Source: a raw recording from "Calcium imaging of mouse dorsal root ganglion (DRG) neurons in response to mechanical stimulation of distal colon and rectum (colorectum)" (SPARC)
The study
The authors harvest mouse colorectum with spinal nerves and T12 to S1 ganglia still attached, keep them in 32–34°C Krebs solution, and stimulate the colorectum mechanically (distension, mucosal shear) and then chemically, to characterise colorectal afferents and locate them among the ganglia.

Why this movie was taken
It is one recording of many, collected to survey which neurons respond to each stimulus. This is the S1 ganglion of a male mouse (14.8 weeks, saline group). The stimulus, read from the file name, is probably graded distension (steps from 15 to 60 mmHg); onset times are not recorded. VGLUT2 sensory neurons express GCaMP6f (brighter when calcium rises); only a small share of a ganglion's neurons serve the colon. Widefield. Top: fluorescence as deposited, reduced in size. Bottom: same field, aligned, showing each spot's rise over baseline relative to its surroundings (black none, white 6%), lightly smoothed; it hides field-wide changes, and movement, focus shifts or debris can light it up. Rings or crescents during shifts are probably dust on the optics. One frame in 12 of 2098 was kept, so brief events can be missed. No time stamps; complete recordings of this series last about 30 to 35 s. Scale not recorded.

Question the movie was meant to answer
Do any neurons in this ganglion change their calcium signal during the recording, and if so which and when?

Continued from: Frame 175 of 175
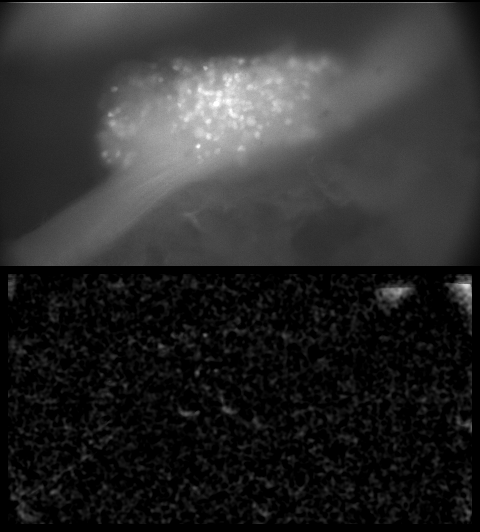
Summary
S1 somata belong to sensory neurons whose peripheral axons can reach the colorectum. Stretch should open mechanosensitive channels in the endings, and spikes invading the soma should admit calcium and brighten GCaMP6f throughout the cell body. No soma convincingly did this. What the movie does record is the pull of the stimulus. The ganglion lies still at first and is then displaced and released four times, at frames 20–44, 52–76, 85–108 and 117–141, by about one, one, two and more than three soma widths. Each hold lasts about five seconds if the recording is about 35 s long, with rests of one to two seconds between. A second distension recording of this ganglion repeats the timing within a few frames; its mucosal-shear recording shows no such steps. This matches four 5 s pressure steps, as published for this preparation (PMC6513768), so the displacement probably dates the distension, although no pressure trace confirms it.

In each hold, somata at the free end and upper margin sharpen, more so with each step; in the larger holds mid-ganglion cells blur. Rise-map signals followed this focus change, tissue edges and dust. After the last release the tissue relaxes slowly, not quite to where it began.

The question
No neuron shows a convincing calcium change, so I can name no responder. The likely stimulus times are known, so this is silence during distension and not merely during rest. A 2% rise lasting about 0.6 s should have shown in nine of ten measured somata, even in the third and fourth holds, and none did. A 3% plateau through the third hold should also have shown. A plateau confined to the fourth hold would have needed about 8%, because the focus change mimics it. The free-end and upper-margin spots at frame 141 are the best candidates, but their cores brighten without their surroundings, and they rise with displacement and are gone by frame 175. The brightest mid-ganglion soma is saturated in this copy and cannot report a rise. In an L6 ganglion of the series, a few somata fill and stay raised by 1–3% with each step, so responses can be seen by this method. Isolated spikes between the kept frames, and neurons outside this focal plane, remain untested. Silence here cannot be called insensitivity.

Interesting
1. The ganglion's displacement probably acts as a built-in record of distension: four graded, evenly spaced pulls. Confidence that they follow the pressure steps is high, that the nerve transmits them moderate. Record colorectal pressure alongside, then repeat with the nerve mechanically isolated; the pulls should vanish while any true response remains.

2. Marginal somata sharpen as central ones blur (frames 118–141). A tilt, or a plain focus change across a domed ganglion, would do this, and either means that each pressure samples slightly different neurons. The focus change is fairly certain, its geometry is not. A z-stack, or distension repeated at several depths, would distinguish them and test for missed afferents.

3. Few colorectal afferents sit in S1 (8.3% of those recorded in PMC6513768), and those found there were mostly high-threshold or low-threshold muscular. A silent plane is therefore not surprising. The full-rate recording should be searched for single-spike transients at the four onsets. Retrograde label from the colon would show whether any colonic neuron lies in view, and nerve stimulation how many spikes a visible rise needs.

